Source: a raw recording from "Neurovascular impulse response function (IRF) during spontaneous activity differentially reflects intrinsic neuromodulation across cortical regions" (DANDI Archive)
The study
The authors image the dorsal cortex of awake, head-fixed mice with a wide-field microscope and ask whether the link between neuronal activity and blood vessels depends on neuromodulators and arousal, and differs across cortex.

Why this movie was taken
It is one of many recordings of spontaneous activity, with no stimulus; it was not picked for what it shows and may be uneventful. Male Thy1-jRGECO1a mouse, 146 days old; one hemisphere, front up, midline at left (may be rotated or mirrored). Four simultaneous panels of the same field, left to right: neuronal calcium (jRGECO1a), norepinephrine (GRAB-NE), total hemoglobin change (blood volume) and deoxyhemoglobin change. Brighter means more; each panel has its own fixed scale, mid-grey not always zero. Single cells are not resolved. Vessel outlines or dimming in the first two panels can be artefacts. Black is outside the brain mask. Smoothed; two frames averaged, about 0.2 s per movie frame, 0 to 37.4 s of a longer run; no motion or bleaching correction by the preparers. No scale bar. Pupil (run median 0.52 of eye diameter) and whisking were recorded separately and are not shown.

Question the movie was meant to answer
How do calcium, norepinephrine and hemoglobin signals vary over the cortex, and in relation to each other, during spontaneous activity?

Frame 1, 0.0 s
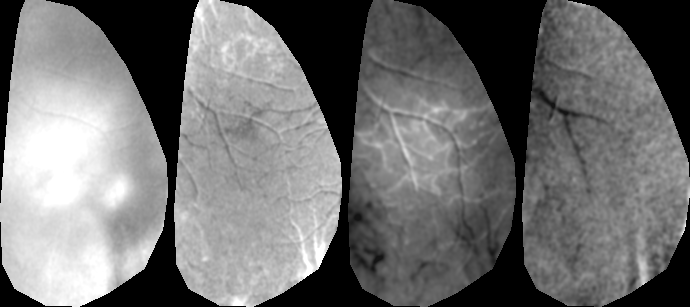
This is the dorsal cortex of one hemisphere, where Thy1-expressing pyramidal neurons carry jRGECO1a, a calcium reporter of their pooled spiking and synaptic drive. Axons from the locus coeruleus release norepinephrine, sensed by GRAB-NE, across the same tissue. Pial arteries feed penetrating arterioles, and veins drain the surface. In general, active neurons and astrocytes relax arteriolar smooth muscle, so blood volume rises about a second later and fresh blood washes out deoxyhemoglobin, while norepinephrine, which rises with arousal, can constrict vessels. The recording asks how these signals covary without a stimulus.

At the start, a large population is already active: calcium is high over medial central and posterior cortex, with a separate lateral focus, probably in somatosensory cortex, while frontal cortex is quieter. Blood volume is raised in central cortex, where a branching network of probably arterial surface vessels stands out, suggesting dilation that follows earlier activity. Deoxyhemoglobin is low along anteromedial vessels, consistent with well-oxygenated blood passing through, but tissue elsewhere shows little pattern. Norepinephrine shows no hot spot matching calcium: GRAB-NE is highest frontally, where fine lines form a ring, and posterolaterally, and lowest over the blood-filled centre. That inverse match with blood volume, and the vessel outlines, suggest hemoglobin absorption. One frame cannot show whether norepinephrine is rising or falling.

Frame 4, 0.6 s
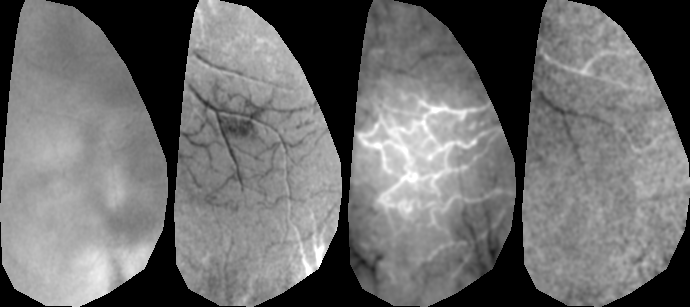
The active pyramidal population is quieting while the arteries that feed it fill. jRGECO1a calcium falls steeply after about 0.2 s, first over central cortex and the lateral focus. By 0.6 s only a weak trace remains there, while posterolateral cortex stays active. Blood volume moves the opposite way: an interconnected, winding network brightens across central cortex and its tissue haze rises too. That pattern fits pial arterioles dilating in delayed response to the earlier activity, although the start of that activity was not recorded.

The straighter vessels seen at 0.0 s do not share this rise and fade against it, so they were probably veins, partly outlined by slight brain movement, and not part of the arterial network. Deoxyhemoglobin has not fallen across the tissue; one anterior vessel, probably a vein, now reads higher, so washout is not yet evident.

The central dimming in GRAB-NE deepens along the filling vessels, so hemoglobin absorption explains it better than falling norepinephrine.

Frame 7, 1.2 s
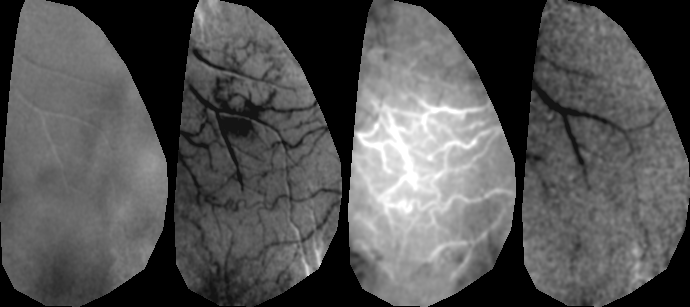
Washout has now arrived: the dilation seen earlier is delivering more oxygen than the tissue uses. The large branching vein draining anteromedial cortex loses deoxyhemoglobin steadily from 0.6 s, and its posterior branch thickens in the blood-volume map, so more, better-oxygenated blood is reaching the veins. Deoxyhemoglobin falls more weakly in the surrounding tissue, and by 1.2 s the frontal vein that read high has reversed too, later than its neighbour.

Arterial filling peaks over central cortex near 1.0 s, then eases, while lateral and posterior branches and frontal tissue stay raised. The pyramidal neurons are meanwhile falling quiet: the last strong calcium, posterolaterally, is gone by 1.2 s, and posteromedial cortex is now lowest. The blood response thus outlasts the activity that probably drove it.

GRAB-NE drops across the tissue as well as along vessels. Widespread blood absorption may explain this, but a real fall in norepinephrine cannot be excluded.

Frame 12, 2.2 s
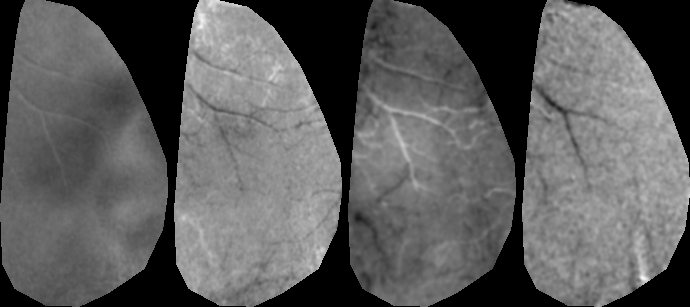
The arteries are emptying about a second after the neurons went quiet, as expected if arteriolar smooth muscle regains tone once the dilating drive stops. The winding arterial network and tissue haze stay full until about 1.4 s, then fade quickly, and most arterial branches are faint by 2.2 s. The medial draining vein holds its blood longer, consistent with blood passing from arteries to veins, although its other branches flicker, probably from slight brain movement. Deoxyhemoglobin bottoms out across the tissue near 1.4 s, then climbs back, and the vein's deficit shrinks: the oxygen surplus is ending.

Pyramidal activity is now patchy. A posteromedial trough deepens until about 1.6–1.8 s and largely recovers by 2.2 s, while central and anterolateral cortex sink and lateral cortex stays mildly active. Blood is clearing as central calcium falls, so absorption cannot easily explain that dip.

GRAB-NE recovers as the vessels empty, strengthening the absorption explanation for its earlier drop; a concurrent norepinephrine rise, which could aid constriction, remains possible.

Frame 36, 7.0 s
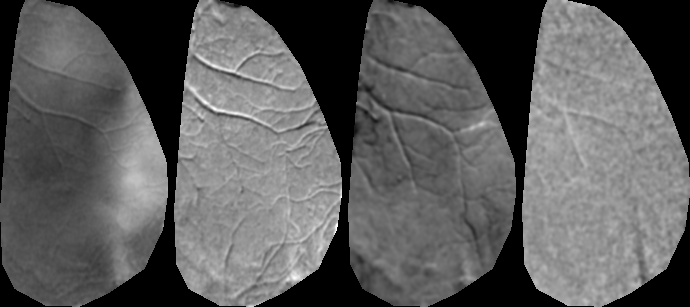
The arteries overshoot their recovery, and then a lateral population of neurons fires in repeated flares. By 3.0 s the winding central and posteromedial network reads below its surroundings and tissue blood volume is low, so the arterioles probably constrict past their earlier tone. Deoxyhemoglobin rises in tissue and most strongly in the draining veins, to a peak near 3.4 s, as expected when slower flow leaves more oxygen to be extracted. Both signals then drift back toward intermediate levels.

Pyramidal activity stays low until about 3.8 s, when calcium rises at the lateral edge and frontally. Lateral cortex flares at 5.0 s and again at 5.6 s, falls nearly quiet by 6.8 s, then jumps to a strong band within one 0.2 s step at 7.0 s, with a weaker frontal zone; medial central cortex stays quiet throughout. The population therefore switches on and off abruptly rather than building up. Paired light and dark vessel edges indicate brain movement, so this may be sensorimotor activity during whisking or body movement. Lateral blood volume is only slightly raised, with no clear arterial filling yet, so flares this brief draw little blood.

GRAB-NE shows no matching focus. It is highest near 3.2 s, when blood volume is low, and then declines, so it cannot be separated from hemoglobin absorption.

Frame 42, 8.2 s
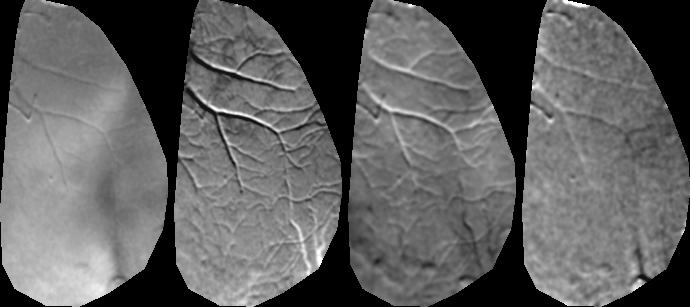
Pyramidal activity moves from lateral to medial and then posterior cortex within a second, and blood begins to answer the lateral burst. Lateral calcium peaks at 7.2 s with the frontal zone, then collapses by 7.4 s. Central cortex, quiet until then, lights up by 7.6–7.8 s alongside a posterolateral focus. By 8.2 s activity covers medial cortex and is strongest posteriorly, while lateral cortex is lowest. This could be a wave or areas recruited in turn, perhaps as the animal moves; edge artefacts show brain movement.

Lateral blood volume rises from about 7.8 s, then spreads frontally. After a slight rise, deoxyhemoglobin falls laterally at 8.0 s and more widely by 8.2 s, so washout starts roughly a second after the lateral calcium peak. Posterior cortex has not yet filled. The bright straight veins probably include movement.

GRAB-NE darkens frontally and along vessels as blood rises, again fitting absorption; no norepinephrine surge is evident.

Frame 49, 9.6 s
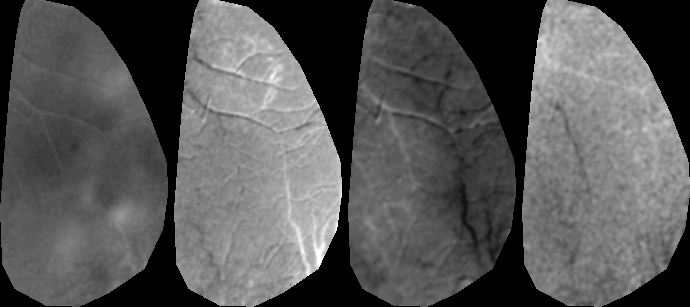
The blood response follows the calcium sequence from lateral to medial cortex. As medial and posterior pyramidal activity collapses after 8.4 s, the winding arteries of central cortex fill, peaking at 8.8 s, about a second after central calcium rose. A posteromedial branch fills last, near 9.2 s. The veins report the same order: the large vein's lateral branch loses deoxyhemoglobin first, at 8.4 s, and its medial branch by 8.8 s. By 9.6 s only the medial branch still carries that surplus oxygen, while tissue and the frontal vein have rebounded.

Lateral and frontal arteries then drop below their surroundings from 9.2 s, a second undershoot after a burst, probably renewed constriction. Small calcium foci flare anterolaterally (8.6–8.8 s), then posterolaterally, without clear local filling yet.

GRAB-NE dims where central vessels fill, then brightens along a frontal network whose arteries are emptying, as absorption predicts. Its wider rise by 9.6 s could also include norepinephrine release.

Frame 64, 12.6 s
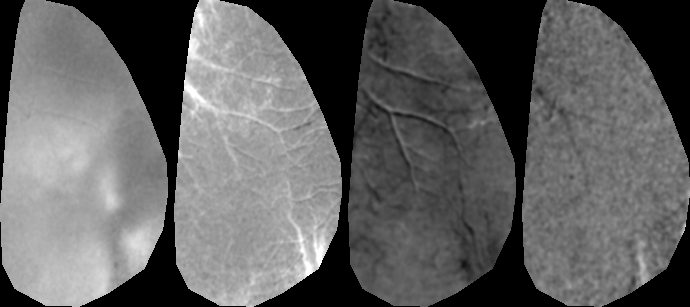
The undershoot after the last burst runs its course, then a large medial population switches on before blood vessels can answer. The lateral artery stays depleted at 10.0 s and a posteromedial branch drops only by about 10.4 s, so the probable constriction follows the same lateral-to-medial order as the earlier filling. Deoxyhemoglobin climbs in tissue and draining veins to a peak near 10.6 s, as expected when slower flow allows more extraction, then falls by 11.2–11.6 s as blood volume recovers.

Pyramidal neurons fire a small burst meanwhile. A posterolateral population flares from 10.4 s and is strongest at 11.0 s, with a weaker rise across medial and central cortex at 10.8–11.0 s. The recovery of blood volume that comes with it is modest and brings no clear arterial filling. The large burst opens posterolaterally at 12.2 s, reaches an oblique central band and a lateral focus by 12.4 s, and by 12.6 s covers medial central and posterior cortex with two sharp lateral foci; frontal and far-lateral cortex respond less. Tissue blood volume is low and arteries have not filled, as expected so early.

GRAB-NE darkens by 11.2 s as blood returns, then brightens at 12.6 s as blood falls. Anteromedial vessels invert with it, so absorption and movement contribute, but norepinephrine release accompanying the calcium burst is possible.

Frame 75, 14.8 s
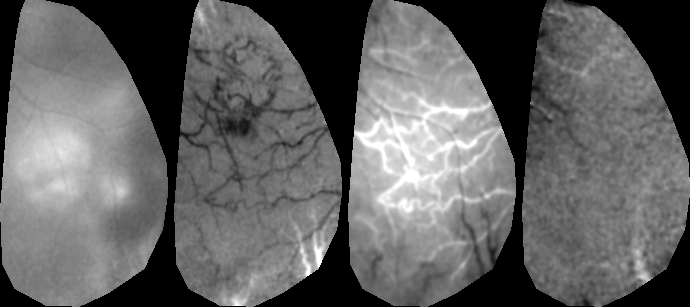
The medial central and lateral pyramidal populations escalate the burst already under way, and after a brief setback the arteries answer with a large dilation. Calcium eases at 13.0 s, climbs again from 13.2 s, peaks medially near 14.0 s, about 10% above baseline, and declines by 14.8 s, while posterior cortex fades first. A small central artery starts filling by 13.4 s, about a second after the burst began.

From 13.6 s blood volume then falls, most frontally and laterally, to a minimum at 14.0 s, while deoxyhemoglobin in tissue and veins climbs until 14.2–14.4 s. Squeezing of vessels should lower both, so arterioles probably constricted briefly while active tissue kept using oxygen; movement could add to it. The winding network opens by 14.4 s and is fullest at 14.8 s, reaching lateral and frontal arteries beyond the calcium foci. Dilation probably spreads upstream along vessel walls. Deoxyhemoglobin then drops, so washout may be starting.

GRAB-NE surges to its highest level so far at 14.0–14.2 s and darkens as arteries fill. Absorption explains part of this mirror course. The surge is larger than the fall in blood volume accounts for, most clearly in central cortex, where blood volume fell least, and red calcium fluorescence leaking into the green channel, 3–9% in a similar microscope (PMC11177117), looks too weak to make up the difference. Real norepinephrine release therefore probably contributes, although it does not visibly lead the fall in blood volume.

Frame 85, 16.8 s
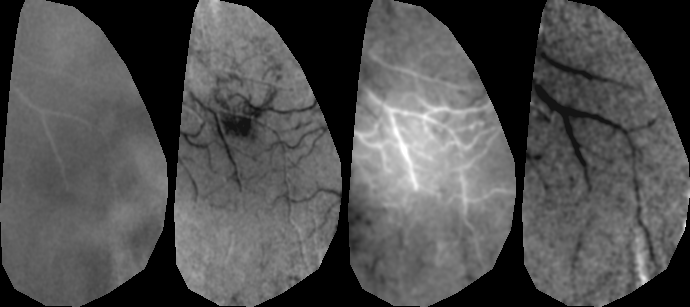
The pyramidal burst renews before ending, prolonging arterial dilation until the veins flush with oxygen-rich blood. The decline noted at 14.8 s was only a brief dip: medial and lateral calcium strengthens again, joins toward anterolateral cortex and peaks at 15.4 s. It collapses by 15.8 s, leaves weak foci at 16.2 s and a central trough by 16.8 s.

Arteries stay full throughout; central tissue and vessels reach maximum volume at 16.2 s, again about 0.8 s after the calcium peak. The winding branches then empty quickly, probably as arteriolar muscle regains tone, while the medial vein stays full.

Deoxyhemoglobin leaves that vein by 15.2 s, then its lateral and frontal neighbours. Tissue bottoms near 16.4 s and recovers slightly, but venous washout persists, showing blood in transit. The veins' brightness in the calcium map probably reflects this lower absorption.

GRAB-NE is darkest at 16.2–16.4 s, then recovers as blood clears; absorption remains the best explanation, with norepinephrine change unresolved.

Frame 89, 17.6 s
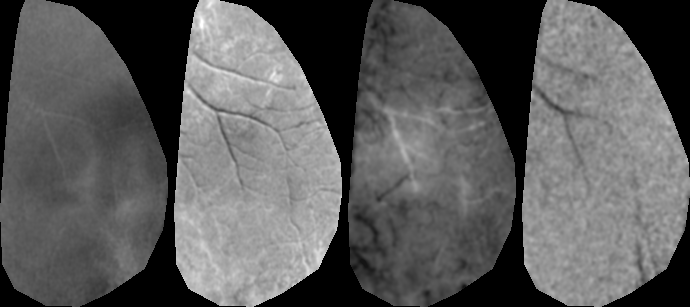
The dilation ends: arteriolar muscle is probably regaining tone 1–2 s after the main calcium burst collapsed. The winding medial and lateral arteries empty quickly from 17.0 s and are mostly gone by 17.6 s, while the medial vein drains more slowly. Posteromedial vessels already read below their surroundings, and a thin branch near that vein's tip turns dark from 17.4 s, perhaps the start of another undershoot.

Deoxyhemoglobin climbs back across tissue, and the veins lose their oxygen surplus, the medial vein last. Its brightness in the calcium map fades too, supporting the absorption explanation.

Pyramidal activity stays low: small foci near the medial vein's tip and posterolaterally flicker, while anterolateral cortex sinks by 17.4 s, without any new broad burst.

GRAB-NE brightens throughout as its dark arterial network and central patch fade, as clearing blood predicts. The edged veins appearing there suggest movement, so an arousal-linked norepinephrine rise remains possible.

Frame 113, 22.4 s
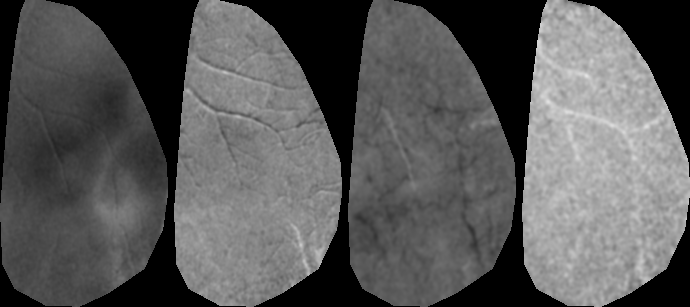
The system completes another cycle of undershoot, burst, dilation and undershoot. Arteries stay depleted at 18.4 s, especially posterolaterally, while deoxyhemoglobin rises in tissue and then strongly in the frontal and medial veins by 19.2 s, fitting slower flow and greater extraction.

Pyramidal neurons restart at the lateral edge and frontally at 18.8–19.0 s, in the same areas as the lateral bursts before. An arc through central cortex follows at 19.2 s and becomes a strong sheet from posteromedial to anterolateral cortex at 19.8 s. Its centre quiets first, leaving a ring of active neurons around a quiet core at 20.0–20.2 s, largely gone by 20.8 s. Deoxyhemoglobin falls in tissue and veins almost together by 20.0 s, with the medial vein lowest last, at 20.8 s, as expected for the vessel that collects this blood. Arterial filling at 20.2–20.8 s is confined mainly to central and posteromedial cortex, so this dilation is more local than the last. A posterolateral population is active from about 21.0 s and is still so at 22.4 s, without local filling, as blood volume falls, venous deoxyhemoglobin rises and central neurons go quiet.

GRAB-NE darkens centrally during filling and brightens along the depleted posterolateral arteries, supporting absorption; its mild frontal darkening at 20.0 s comes with a small frontal rise in blood volume, so it fits too.

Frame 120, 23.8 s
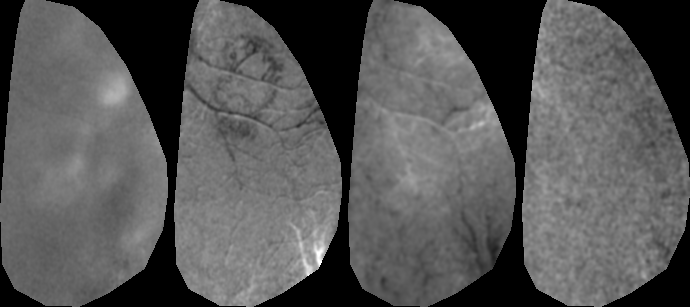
Lateral pyramidal neurons fire a brief burst, and blood vessels answer about a second later. From the posterolateral focus, calcium extends by 22.6 s into a narrow band toward the lateral edge, peaks laterally and frontally at 22.8 s and collapses by 23.2 s. Smaller central, anterolateral and posterolateral foci follow; by 23.8 s a compact anterolateral one dominates.

An anterolateral artery empties further while the burst fires and is darkest at 22.8–23.2 s, so local firing does not at first prevent a deeper undershoot; whether constriction already under way or a brief constricting drive causes this cannot be seen. Frontal, lateral and central tissue then fills at 23.6–23.8 s. Deoxyhemoglobin, high in the veins through 23.4 s, falls first in lateral tissue at 23.6 s, then widely by 23.8 s as the veins lose their contrast: washout begins.

Posterolateral arteries instead deplete further at 23.4 s despite local activity, so constriction may prevail there, although brain movement could contribute.

GRAB-NE darkens along a winding frontal network and centrally as blood returns, and brightens along the depleted posterolateral arteries. Absorption explains both; norepinephrine-driven constriction there remains untested.

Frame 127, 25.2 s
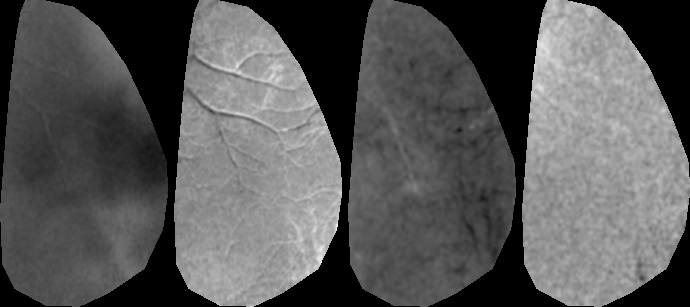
The small dilation that followed the lateral burst ends, its oxygen-rich blood passes through the veins, and another undershoot begins. Central blood volume peaks near 24.0 s, eases by 24.4 s, then falls widely. From 24.8 s winding frontal and lateral arteries drop below their surroundings, probably as arterioles constrict, while the medial venous branch stays full longest.

Deoxyhemoglobin leaves the frontal and lateral veins first, from 24.0 s, and the medial branch by 24.4 s. That surplus is gone by 25.0–25.2 s, when tissue levels climb, as slower flow would predict.

As the anterolateral focus collapses, pyramidal activity appears posterolaterally from 24.0 s, shrinks to a small focus by 24.8 s and leaves a deep lateral trough at 25.2 s. Posterolateral arteries stay depleted about a second after this activity, so local firing does not always produce visible filling; it may be too weak to overcome constriction.

GRAB-NE loses its dark central patch and frontal network as blood clears, supporting absorption. Edged veins at 25.2 s suggest movement, so arousal-linked norepinephrine release could add to the broad brightening.

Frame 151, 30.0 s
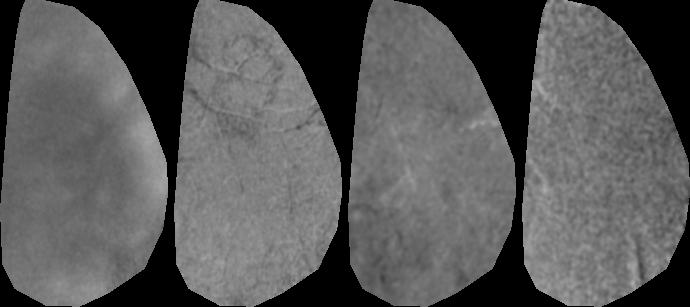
The cortex runs another full cycle of burst, dilation and undershoot, then starts the next. Medial central and posterior pyramidal neurons are strongly active by 26.0 s, while arteries are still depleted and veins carry high deoxyhemoglobin. By 26.8 s calcium is more diffuse, central tissue and the medial vein have filled, and deoxyhemoglobin has fallen widely.

Neurons then go quiet except for a posterolateral focus at 27.6 s; beside it, posterior cortex, which fired strongly at 26.0 s, sinks into a deep trough at 28.0 s. Frontal and lateral arteries drop first, while the medial vein stays full; the posteromedial artery follows by 28.4 s, when venous deoxyhemoglobin peaks. Central calcium returns by 29.2 s; by 29.8–30.0 s blood volume has recovered and deoxyhemoglobin is low, as a lateral band of neurons activates. Bursts have recurred about every three seconds since 20 s. Intrinsic vasomotion may add to neural drive, but this pace of about 0.3 Hz is faster than the 0.05–0.25 Hz usually assigned to it in awake mice (PMC12361817).

GRAB-NE still mirrors blood volume in time. Its frontal ring, present since the first frames, turns bright as frontal blood volume falls and dark as it returns, so it behaves as a fixed spot of strong or poorly corrected absorption, although hemoglobin shows no ring itself. A local norepinephrine change is unlikely to account for it.

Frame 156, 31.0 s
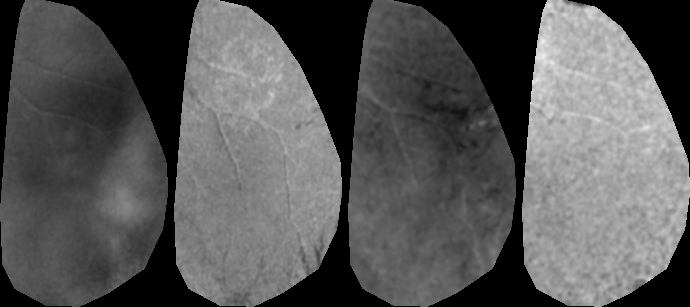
The frontal and lateral arteries enter another undershoot, and this time no local filling follows the lateral burst. The lateral calcium band is mostly gone by 30.2 s; it was weaker than the burst at 7.2 s, which did bring filling, so the drive may have been too small. A compact posterolateral population fires at 30.4–30.6 s, spreads and dims, then joins a broad lateral zone at 31.0 s. Frontolateral neurons probably fall quiet, since their calcium trough deepens while blood volume is low.

Central vessels are still full at 30.4 s, but anterolateral arteries are already dropping below their surroundings and frontal tissue empties with them, probably by constriction. Deoxyhemoglobin rises widely from 30.6 s and reaches the veins by 31.0 s, fitting slower flow and greater extraction. The main vein also looks slightly bright in the calcium map here, although its deoxyhemoglobin is no longer low, so movement probably adds to that outline.

The frontal GRAB-NE ring flips from dark to bright as frontal blood volume falls, again favouring absorption; norepinephrine-driven constriction remains possible.

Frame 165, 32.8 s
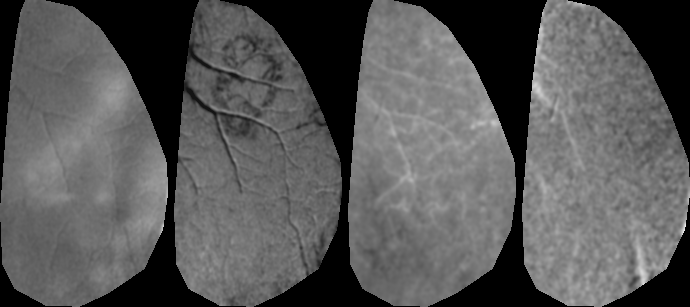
The undershoot bottoms out, then a widespread pyramidal burst is followed by renewed dilation. Depletion spreads from frontolateral to central arteries by 31.6 s, and deoxyhemoglobin climbs in tissue and veins to a strong frontal and venous peak at 31.8–32.0 s, fitting slow flow with greater extraction, perhaps exaggerated by brain movement.

Pyramidal neurons are mostly quiet until 31.6 s, with deep posterior and anterolateral troughs. Activity restarts at the lateral edge and frontally at 31.8 s. By 32.0 s calcium has jumped broadly, led by a sharp lateral focus; anterolateral and medial central populations join by 32.2–32.4 s, then all dim into a diffuse arc by 32.8 s. This repeats the order seen at 7.0–8.2 s and at 18.8–19.8 s, lateral edge first and central cortex after.

Arteries are still depleted at 32.0 s, but blood volume recovers by 32.4 s, and winding central branches fill by 32.8 s, about a second after the burst's onset. Tissue deoxyhemoglobin then falls sharply and most veins lose their excess, the medial branch last.

The frontal GRAB-NE ring brightens during depletion and turns dark as blood returns, as absorption predicts, although total hemoglobin shows no matching ring; norepinephrine change remains unresolved.

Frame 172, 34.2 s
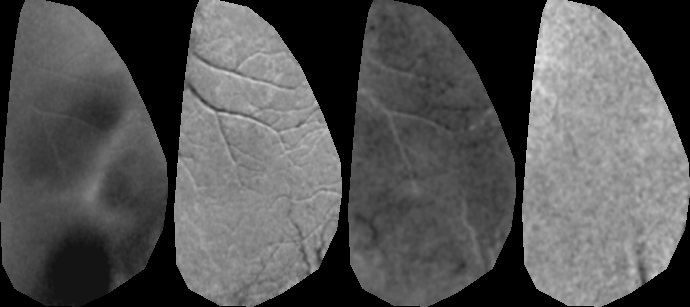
The dilation peaks and collapses while pyramidal activity narrows to an arc beside deeply quiet cortex. The winding central arteries are fullest at 33.0–33.2 s, about a second after the burst began. A lateral artery is already darkening by 33.2 s; most branches have emptied by 33.6 s and tissue volume keeps falling, fitting renewed constriction. Straighter medial and posterolateral vessels, probably veins, stay full. Deoxyhemoglobin leaves the frontal and lateral veins by 33.0 s and the medial branch slightly later; by 34.0 s this surplus has largely gone and tissue levels climb.

Posterior neurons, probably in visual cortex, sink from 33.6 s to more than 6.8% below baseline at 34.0–34.2 s, the lowest calcium so far, in the same area that dipped at 28.0 s; their firing has probably almost stopped. An anterolateral trough follows. Falling blood absorption should brighten calcium, so it cannot explain either trough. Between them, an arc of neurons from anterolateral to central and posterolateral cortex stands out at 33.8–34.0 s, then weakens, with no arterial filling yet.

GRAB-NE loses its frontal ring and brightens everywhere as blood clears. Absorption predicts this, but norepinephrine-driven constriction remains possible.

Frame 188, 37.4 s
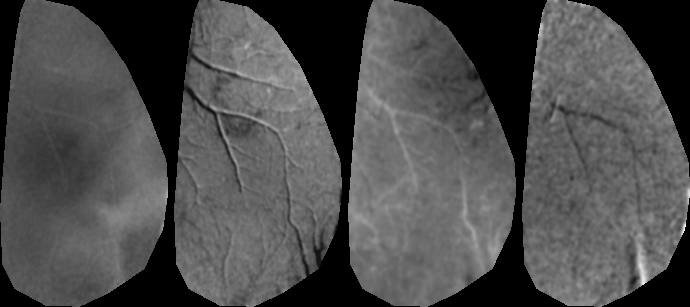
The arteries pass through a deep undershoot, then refill in central and posterior cortex while frontolateral branches stay constricted. By 34.8–35.2 s winding central and posteromedial arteries read below their surroundings, and deoxyhemoglobin climbs in tissue and veins, fitting slow flow and greater extraction. Blood volume begins a partial, uneven recovery from about 35.4 s, before the next broad burst, so arteriolar rebound or vasomotion may contribute; it dips again at 36.2 s, and clear central filling comes only at 36.8 s, after the burst.

Pyramidal activity shrinks to lateral and posterolateral foci beside a deep frontolateral trough at 35.6–35.8 s, where calcium falls more than 6.8% below baseline. By 36.2–36.4 s anterolateral, central-lateral and posterolateral populations fire together, then fade, leaving a central trough by 37.4 s. Deoxyhemoglobin stays high in the veins at 36.4 s, falls across tissue by 36.8 s and clears from veins by 37.4 s as posteromedial branches fill. Anterolateral arteries remain depleted despite that burst, so coupling differs between areas here.

GRAB-NE falls slowly as blood returns, by about the amount hemoglobin predicts. The dark patch beside the medial vein is a fixed spot that also darkened at 1.0 and 16.0 s when blood volume was high, so absorption explains it and no separate norepinephrine change is evident.

